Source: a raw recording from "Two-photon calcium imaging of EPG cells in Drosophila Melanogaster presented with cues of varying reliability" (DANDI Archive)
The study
The authors image EPG neurons, the head-direction (compass) cells of the Drosophila central complex, in head-fixed flies walking on an air-supported ball. They ask how cue reliability shapes the head-direction signal and how cues are combined and learned.

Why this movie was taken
It is one of many recordings across flies and cue conditions. Here a bright stripe and wind are presented together, both in closed loop (moving with the fly's own turns). Adult female, fly 39, 60D05/GCaMP7f; GCaMP7f brightens with calcium, a proxy for activity. The protocerebral bridge runs across the frame; each half maps the full circle of directions. Top: fluorescence, mean of 12 planes. Bottom: same view, rise above each pixel's 20th percentile in the clip; leftover brain movement also shows there. 183 frames, 0 to 59.49 s, about 0.33 s apart, each averaging 3 volumes; smoothed, motion-corrected in plane, rotated, possibly mirrored; scale not recorded. The clip is an excerpt, the one with most turning of three random stretches. Recorded heading (not visible): within about 35° of start until about 34 s, then mostly one direction, to about -92° at 42 s, -282° at 48 s, -335° at 54 s and -301° at 58.5 s.

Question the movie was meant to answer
How does activity across the bridge relate over time to the fly's heading when both cues are available?

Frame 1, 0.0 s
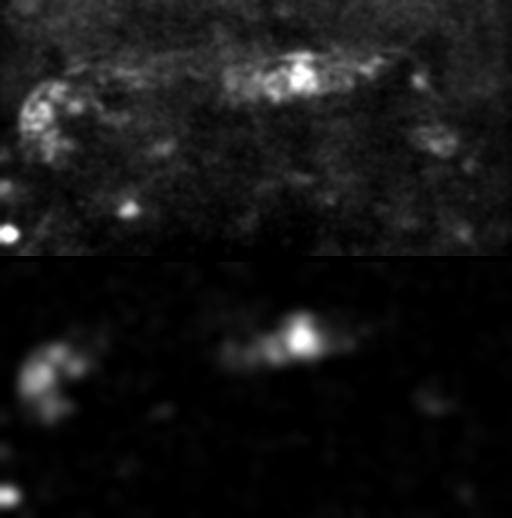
EPG neurons are the fly's compass cells. Work elsewhere shows that each samples a wedge of the ellipsoid body and sends an axon to one glomerulus of the protocerebral bridge. Recurrent excitation and broad inhibition make the population a ring attractor that holds one activity bump. Turning signals shift the bump, while visual and wind inputs, relayed by ring neurons through plastic inhibitory synapses, anchor it to the world. Because each half of the bridge maps the full circle, one heading should appear as two bumps that travel in the same direction along the bridge, each wrapping to the other end of its half. With stripe and wind both turning with the fly, the experiment asks how faithfully the bumps follow heading.

At the start the compass already holds a paired state. GCaMP7f calcium is concentrated in glomeruli near the middle of the bridge and in the curved lateral end of one half, while the stretch between them is quiet and the opposite lateral end is only weakly active. One medial and one lateral bump is what a single heading should give, so the central peak probably belongs to the half opposite the lateral one. Compact bright spots below the bridge are probably EPG cell bodies. One frame cannot show tracking; the recorded heading is the reference to come.

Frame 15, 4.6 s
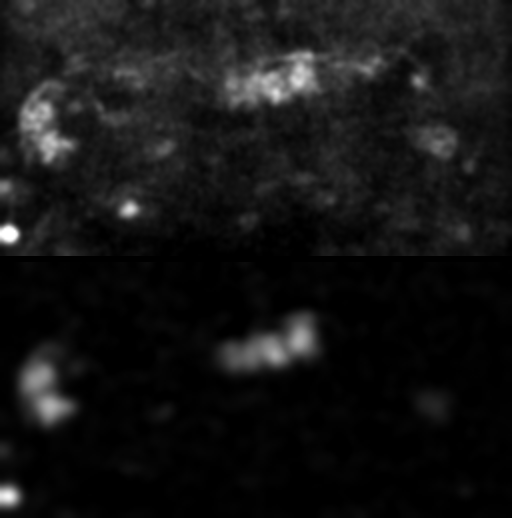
The two bumps rock back and forth together, as expected if one ring attractor state drives both copies. Up to about 2 s, calcium in the lateral arc spreads from its tip toward the midline while the central bump gains a shoulder away from the arc, so both move the same way along the bridge. Between 2.3 and 2.9 s both reverse quickly, by about a glomerulus: the arc's tip lights up and central activity spreads back across the midline. After a partial return at 3.9 s, both are back in that state at 4.6 s, with the central peak dimmer and broader.

The opposite lateral tip fades with the first shift and faintly returns with the second, consistent with wrap-around. The central band therefore probably includes medial glomeruli of both halves, with its peak in the half opposite the arc.

The fly's recorded heading swings the same way, to -8° at 1.5 s and +25° at 3 s, so turning signals probably pushed the bump each way, with negative heading carrying it from the arc's tip toward the midline. By 4.5 s heading has come back to +9° while the bump stays put, so the match is loose and some drift is likely.

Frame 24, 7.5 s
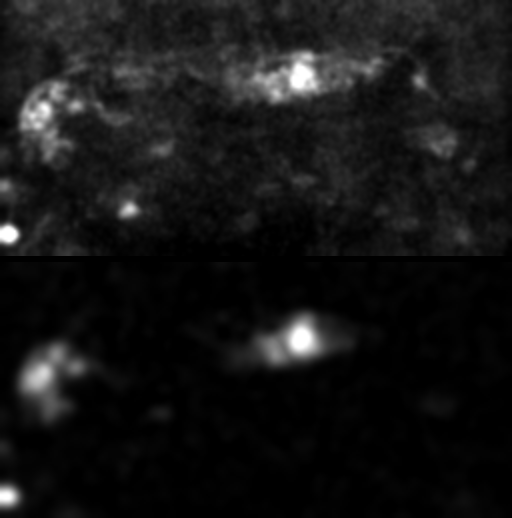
The compass state shifts again in the direction of the first swing, in two steps with a return between them. By 5.9 s calcium builds in the central glomerulus farthest from the arc and thins on the arc's side of the midline, but at 6.5 s the broad pattern is back. Between 6.5 and 7.2 s the bumps move decisively: the arc's activity leaves its tip and spreads toward the midline, while the central bump sharpens and by 7.5 s extends further from the arc.

The opposite lateral tip dims as the arc-side medial glomeruli do, supporting wrap-around: each half had a bump straddling its two ends, and both have now largely moved off that seam.

The fly turned by about -18° between 6 and 7.5 s, the sign that moved the bumps this way before, so turning input probably drove the step. The bumps travel about 40°, however, so they do not copy the turn degree for degree. The central peak's strong brightening, with little gain in the arc, may reflect re-centring on one glomerulus or uneven reporter signal; stronger drive during movement is also possible.

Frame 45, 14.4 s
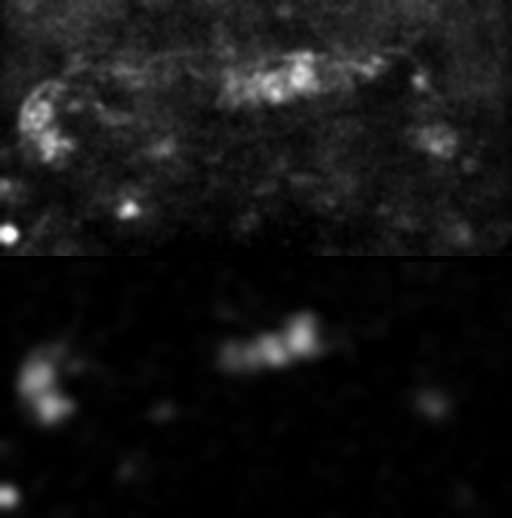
The compass mostly holds one state for over 5 s, then steps back to the broad, seam-straddling one. From 7.5 to 13.4 s much the same arc glomeruli and central glomerulus stay active, with two excursions of about half a glomerulus, near 9.5 and 13.4 s: arc activity reaches further toward the midline as the central bump's far shoulder strengthens. The first has receded by 10.8 s. From 13.4 to 14.4 s the second gives way to a reversal of about a glomerulus. The arc's midline-side spots fade as its tip brightens, and central activity spreads across the midline toward the arc.

The arc-side medial glomeruli and the opposite lateral tip brighten together, so both wrap-around ends reappear at once, strengthening that reading.

Recurrent excitation and the two cues probably hold the state, since recorded heading also varies by only about 7° here. That makes the step back hard to explain as a turn: heading changes by about 4° while the bump moves about 45°. Internal drift, or a brief turn and return between the 1.5 s heading samples, is likelier. The central peak stays bright throughout the hold and dims on spreading, favouring re-centring or uneven reporter signal over a brief movement-related boost.

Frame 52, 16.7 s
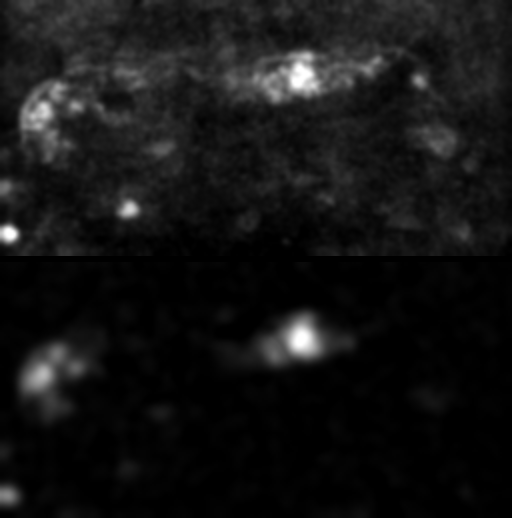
The compass leaves the seam-straddling state and returns to roughly the glomeruli it held from 7.5 to 13.1 s. The broad state persists with little change to 15.0 s. By 15.7 s the bumps have moved: the arc's tip dims as its midline-side glomeruli light up, and the main central glomerulus brightens sharply while the arc-side medial glomeruli fade. A slower tail follows to 16.7 s, as the arc tip weakens further and a faint shoulder appears on the central bump's far side. The opposite lateral tip fades with the arc-side medial glomeruli, as wrap-around predicts.

The recorded heading moves the matching way, from -4° at 15 s to -13° at 16.5 s, so a small turn may have started the step, with neurons ahead of the bump recruited while inhibition silenced those behind. The bump moves about 30°, three times the turn, so part of the step is probably the state settling back toward the position its cues anchor after the earlier slip. The slow tail could be further turning or partly GCaMP7f's lag in reporting falling calcium.

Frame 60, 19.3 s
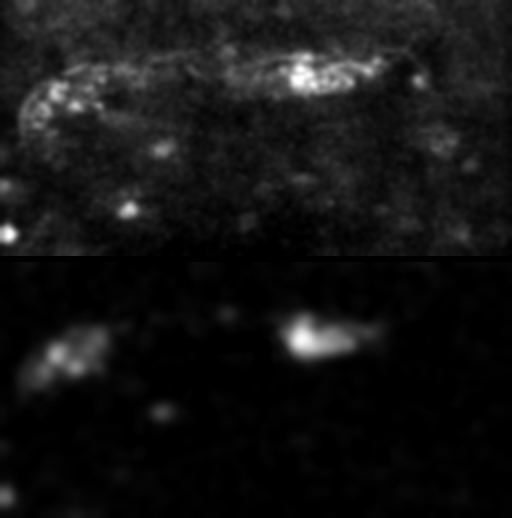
The compass keeps moving in the same direction, and both bumps advance gradually by about one glomerulus. By 17.7 s calcium has left the arc's extreme tip and thinned in the arc-side medial glomeruli, and the opposite lateral tip has faded with them, so both copies are now off the seam. From 18.3 s new territory is recruited: activity in the arc moves into its midline-side glomeruli, while the central bump loses its arc-side shoulder and fills the next glomerulus outward. The brightest central spot stays put while the bump's mass shifts past it, which favours uneven reporter signal there.

Rising calcium ahead of the bump cannot be indicator lag, so the slow tail noted at 16.7 s was probably real movement. The fly is turning slowly the matching way, by about -15° since 16.5 s, so turning input probably drives the advance, though the bumps cover nearly three times that angle. A compact spot below the bridge brightens from about 18 s alongside these glomeruli, and is probably the cell body of an EPG neuron joining the bump.

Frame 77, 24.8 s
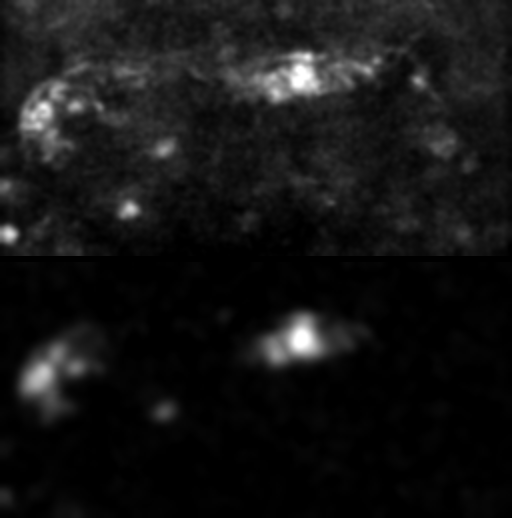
The compass hovers around the advanced state reached at 19.3 s, then steps back toward the seam. Between 20.3 and 22.2 s the bumps slip back by about half a glomerulus: the arc's activity weights toward its tip, the brightest central glomerulus gains over its outward neighbour, and a faint arc-side shoulder appears. By 22.9 to 23.9 s both bumps are again close to where they began. Within the next second they reverse clearly, by almost a glomerulus, as the arc's tip lights up and its midline-side glomeruli dim, while the arc-side medial glomeruli fill and the outward ones fade.

Recorded heading follows the same sequence in miniature: it backs up from -28° to -19°, reaches -23° at 22.5 s, and then backs up again toward -11° at 25.5 s. Turning input, with inhibition silencing the neurons left behind, is therefore the likeliest driver, although the bump's swings are several times larger than the turns. The opposite lateral tip has not clearly risen, so wrap-around there is incomplete or too weak to see.

The compact spot below the bridge dims after the slip, recovers with the second advance and is still bright just after the reversal. It follows the outward glomeruli by about a second, as slow calcium in the cell body of an EPG neuron would.

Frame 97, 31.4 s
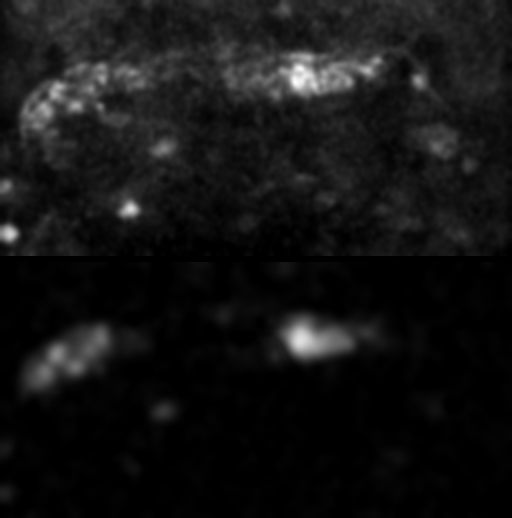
The compass first holds its near-seam state, then advances again by about one glomerulus. Until 28.8 s both bumps stay close to where the last reversal left them, apart from a forward excursion of about half a glomerulus near 26 s that is largely undone by 27.1 s. From 29.1 s calcium leaves the arc's extreme tip and then, by 30.4 and 31.4 s, fills its midline-side glomeruli. The central bump meanwhile recruits its outward neighbour and finally loses its arc-side shoulder.

This gradual, matched movement resembles the advance at 19.3 s. The fly begins a slow turn of the matching sign, at about 4° per second from 28.5 s, so turning input is probably shifting one attractor state. About one glomerulus is roughly 45° if eight tile the circle, however, while heading changes by only about 12°. The bump is moving ahead of the fly, through drift or an over-strong response to turning.

The putative cell body dims during the hold and recovers as the outward glomeruli fill, which supports its being an EPG neuron of that part of the ring.

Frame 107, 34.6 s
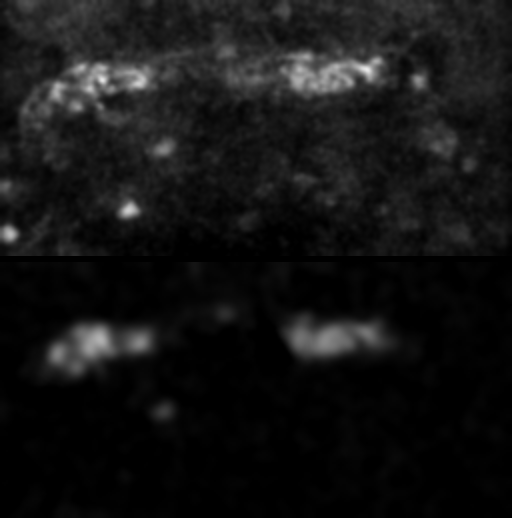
The compass breaks out of the range it has occupied so far, faster than the fly is turning. Until 33.7 s the bumps only fluctuate forward and back by less than half a glomerulus. At 34.0 s the arc's midline-side edge starts to gain calcium, and by 34.6 s a new patch nearer the midline is strongly active while the arc's tip has emptied. The central bump moves the same way: its long-dominant bright spot dims and activity spreads evenly into the outward glomeruli.

Turning signals probably excite neurons ahead of the bump while broad inhibition silences those behind. The direction fits the slow negative turn, but recorded heading changes steadily, by about 5° per second, with no jump at 34 s, while the bump jumps by about 25° between 33.7 and 34.6 s. It now stands roughly a glomerulus further along than heading predicts. The jump is therefore probably not a faithful readout of turning: drift, an over-strong turning input, or an uneven mapping of heading onto the bridge could each explain it, and the movie does not separate them. The putative cell body stays modestly active, adding little.

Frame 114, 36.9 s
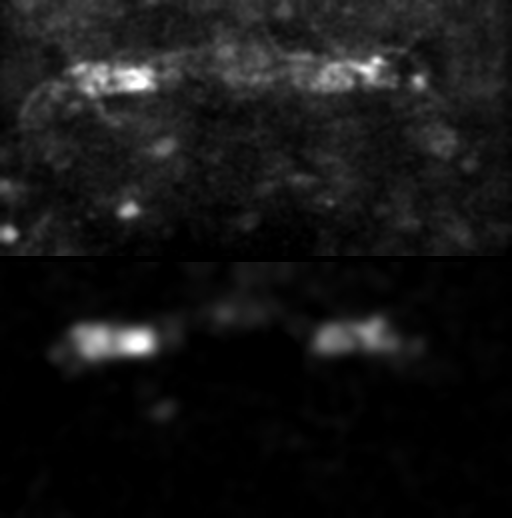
The compass keeps advancing in the direction begun at 34 s, shifting both bumps by a further two thirds of a glomerulus, though not smoothly. By 35.3 s calcium drains from the lateral arc and its midline-side patch brightens, while the central bump vacates its arc-side end. Between 35.6 and 36.0 s both slip back slightly, with the abandoned edges faintly refilling. By 36.3 s they have advanced again and then hold, with the central bump's weight now in its outward glomeruli and only a faint shoulder beyond.

The direction fits the growing negative heading, so turn-driven excitation ahead and inhibition behind probably contribute. The amount does not fit: the bumps have moved about 110° from the start, while heading has reached only about -45°. The compass has run ahead of the fly by more than a glomerulus, and the two cues are not pulling it back yet. The steady heading record shows no reversal to match the small backslip.

Only the arc-half bump brightens strongly, so uneven reporter signal is likelier than a general rise in drive, although unequal input to the halves is possible. The putative cell body dims, as expected if its glomerulus is being left behind.

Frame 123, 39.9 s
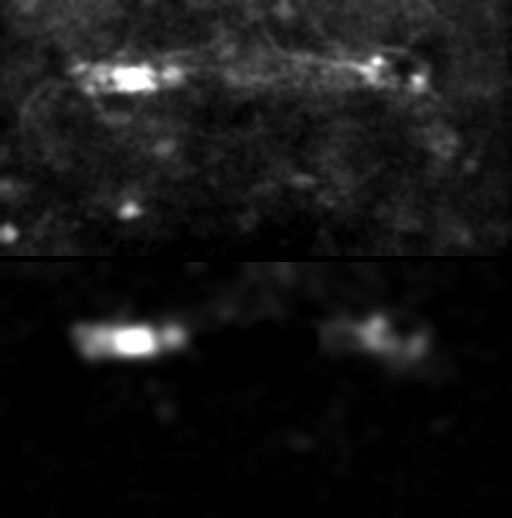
The compass keeps advancing in the direction begun at 34 s, now by a slow, graded shift of somewhat less than a glomerulus in both copies. Little moves until 37.6 s. By 38.6 s calcium has begun to appear ahead of each bump: a small patch forms on the midline side of the arc-half bump, and the opposite bump extends toward its lateral end. Both leading edges strengthen by 39.9 s, while the arc-half bump's lateral side thins and the other bump's midline-side glomeruli largely empty.

The direction matches the continuing negative turn, and the bump's average speed of about 10° per second is closer to the fly's 6° per second than during the earlier jump. Turn-driven shift is therefore likely here, but it does not remove the earlier mismatch: the bump remains 65 to 80° further along than heading. Either the cues are anchoring the compass only weakly, or heading maps unevenly onto this part of the bridge.

The arc-half peak brightens as the opposite bump weakens, which argues further against a general rise in drive and favours uneven reporter signal or unequal input to the halves. The putative cell body fades further, as expected if its glomerulus now lies behind the bump.

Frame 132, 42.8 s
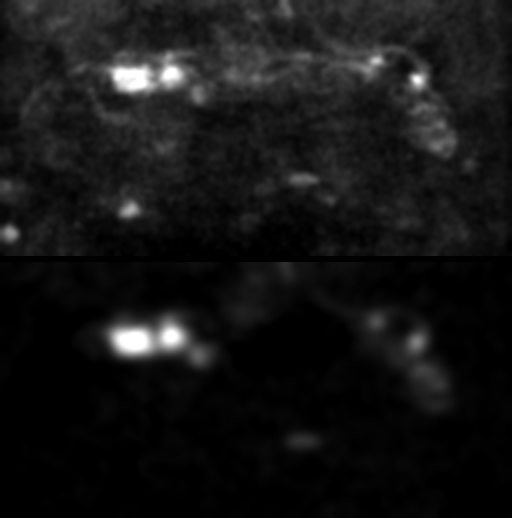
The compass first pauses, perhaps slipping back slightly, and then advances quickly by most of a glomerulus. Until 40.9 s the arc-half bump's leading patch dims a little while the opposite bump's midline-side shoulder persists. That shoulder fades by 41.2 s, and between 41.8 and 42.8 s both copies clearly move. The arc-half bump empties its lateral glomeruli, strongly fills the leading patch and recruits a new glomerulus nearer the midline, while the opposite bump spreads into its curved lateral end.

During the pause the fly keeps turning, at about 9 and then 14° per second, so heading begins to close on a bump that had run ahead. The bump's own speeding up, to about 30° per second, coincides with the recorded onset of the fast negative turn near 42 s, at 38° per second. Stronger turning input probably recruits neurons ahead while inhibition silences those behind. The opposite bump is now nearing the end of its half, where it should wrap.

The earlier putative cell body has faded, while another compact spot below the bridge brightens, probably the soma of a newly recruited EPG neuron.

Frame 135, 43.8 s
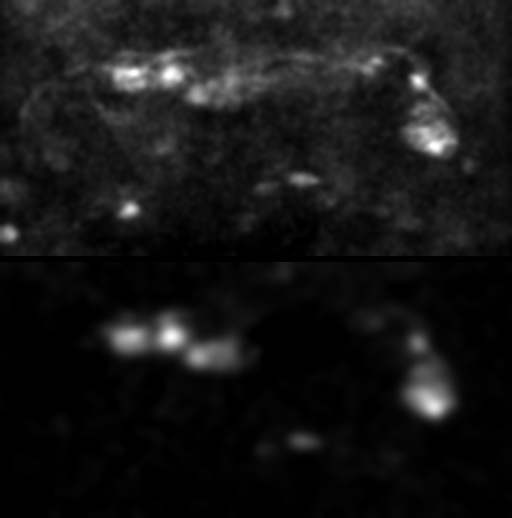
The compass continues its fast advance, moving both copies by about two thirds of a glomerulus in a second. The arc-half bump's trailing peak dims steadily while the patch ahead strengthens and calcium spreads into glomeruli close to the midline. The opposite bump loses its most medial spot and fills its lateral end, with the extreme tip now brightest. Since 43.1 s no backslip interrupts this. The bump moves at about 30° per second while the fly turns at about 40° per second, which favours turn-driven shift in this stretch. Because the bump started well ahead, it still leads heading by more than a glomerulus.

Activity still trails behind the arc-half front, stretching the bump. GCaMP7f's slow decay probably contributes, so the true peak may be further ahead than it appears. The opposite bump has reached its seam but has not clearly reappeared at its medial end, so wrapping is not yet shown. Its brightening while the arc-half peak dims reverses the earlier imbalance, favouring local reporter differences over lasting unequal drive. The newer putative soma brightens slightly, and a fainter neighbour appears, possibly another recruited neuron.

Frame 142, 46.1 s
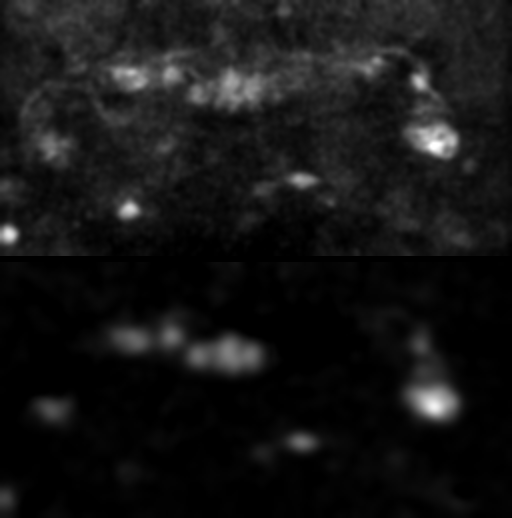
The compass now wraps: both copies reach the ends of their halves, and activity reappears at the opposite ends. In the arc half, trailing glomeruli dim steadily as calcium builds around the midline. From about 44.5 to 45.1 s, the long-silent arc tip begins to light up, and it keeps strengthening to 46.1 s. The other copy loses its more medial glomeruli and concentrates in its lateral tip, while the midline group spreads toward that half, probably into its medial glomeruli. This supplies the wrap not yet shown at 43.8 s and supports one ring state read out twice.

The shift continues the negative turn without a backslip, but it is a graded handover of only about half a glomerulus over 2.3 s, near 11° per second. The fly has not slowed to match: recorded heading sweeps about 85° in this time. Heading therefore catches up, and the bump's lead of about 55° disappears. The cues probably hold the compass back until it agrees with the world again, though a limit on how fast this bump moves is possible. The trailing glomeruli fade over about two seconds, far slower than the roughly 0.1 s GCaMP7f decay measured after spike bursts in mouse cerebellar boutons (PMC12045362), so their drive was probably withdrawn gradually as the bump slowed.

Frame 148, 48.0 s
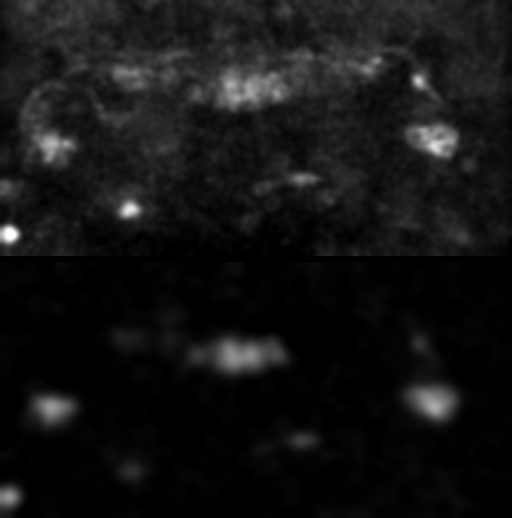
The compass completes most of its handover across the seam: both copies now straddle the two ends of their halves. The last trailing glomeruli of the arc half mostly fall silent by 47.1 s, while the arc tip keeps brightening and the midline group extends into the opposite half. The opposite lateral tip dims gradually and loses its medial tail, so calcium is shared more evenly between the two tips.

Most of the shift, about two thirds of a glomerulus, occurs by about 47 s. The trailing glomeruli then faintly refill until 47.7 s and fade again, probably a brief slowing or correction, though this is close to flicker. The fly's turn itself eases from about 30 to 15° per second around here.

The recorded heading of about -282° is 78° short of a full turn, under two glomeruli, and the bump is short of its starting position by about the same amount. The lead it carried through the early part of the turn has gone, so compass and heading again agree to within about 10°. This return to the original relationship favours cue anchoring over accumulated drift.

The recently active putative soma dims while two others brighten, suggesting that different EPG neurons now carry the bump.

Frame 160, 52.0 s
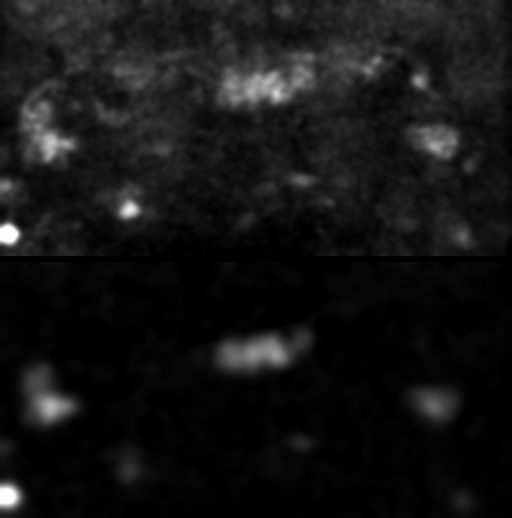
The compass slows to a hover at the seam, then steps forward by about half a glomerulus. At 48.7 s the central activity strengthens on the far side of the midline and the arc gains a faint shoulder, while the opposite tip dims. This small advance mostly holds until about 50.7 s, as the last traces in the trailing glomeruli of both halves fade. By 51.3 s the state slips back: the opposite tip and arc-side medial glomeruli refill and the arc's shoulder disappears. Between then and 52.0 s both copies step forward, with calcium filling the arc beyond its tip and a new outward glomerulus in the central bump, while the opposite tip dims.

Recorded heading has the same shape: -282° at 48 s, -304° at 49.5 s, a pause at -302° at 51 s, then on toward -324° at 52.5 s. Over this interval bump and heading both move about 35°, the closest agreement so far. The slip of about 10° goes with that pause, though heading itself backs up by only 2°. Weaker turning input probably lets recurrent excitation and the cues hold the bump between steps. The fading opposite tip brings the pattern nearer its starting state, strengthening the case for cue anchoring.

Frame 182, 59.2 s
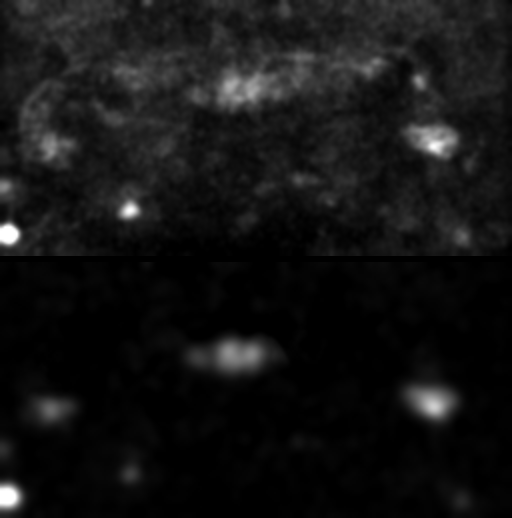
The compass oscillates across the seam and then reverses, ending about a glomerulus back from its most advanced position. Both copies peak at 52.3 s, slip back at 53.3 s, and peak again at 54.3 s, when the arc's upper glomeruli and the outward central glomerulus fill as the opposite tip dims. They retreat at 55.6 s, advance marginally furthest at 56.2 s, then move back steadily to 59.2 s. By the end the arc and outward glomeruli have emptied, the opposite tip is strongest, and calcium reaches further into the arc-side medial glomeruli.

The recorded heading supports tracking of the slow trend: it peaks at -335° at 54 s, within the fly's initial range once a full turn is allowed for, stays at -331° at 57 s, then returns to -301° at 58.5 s as the bumps back up. The final pattern resembles that near 48 s, at -282°. Opposite turning input probably drove the reversal, with both cues anchoring it. Rising calcium at the opposite tip shows renewed recruitment there, so indicator decay alone cannot explain it. The swings of 15 to 30° between 53 and 57 s have no counterpart in heading, which varies by only 4° from 54 to 57 s, so they are probably jitter of the bump unless the fly turned and returned between samples.

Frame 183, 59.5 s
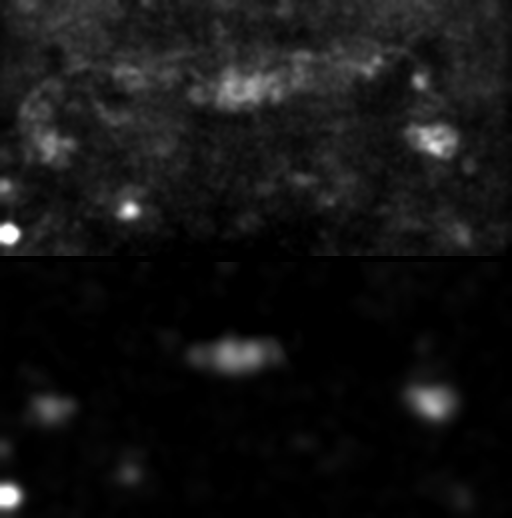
The compass did not visibly move over this last third of a second. Both copies still straddle the seam, with calcium shared between the two lateral tips and the medial glomeruli on both sides of the midline. The opposite tip is slightly dimmer and the central bump's outward edge slightly stronger, but these differences are within frame-to-frame flicker. The retreat seen to 59.2 s has therefore at least paused, and recurrent excitation with the two cues is probably holding the bump here.

Across the clip, the paired bumps moved as one, rocked in a small range while heading was nearly steady, travelled almost a full circle along the bridge in the direction of the long turn, wrapped, and backed up as heading reversed. They did not follow degree for degree: from about 34 to 44 s they ran 40 to 80° ahead of heading, then let it catch up by about 46 s. That supports one ring state tied to heading over the whole turn, with a loose link along the way. Because turning signals, stripe and wind all changed together, this recording cannot say how much each contributed.

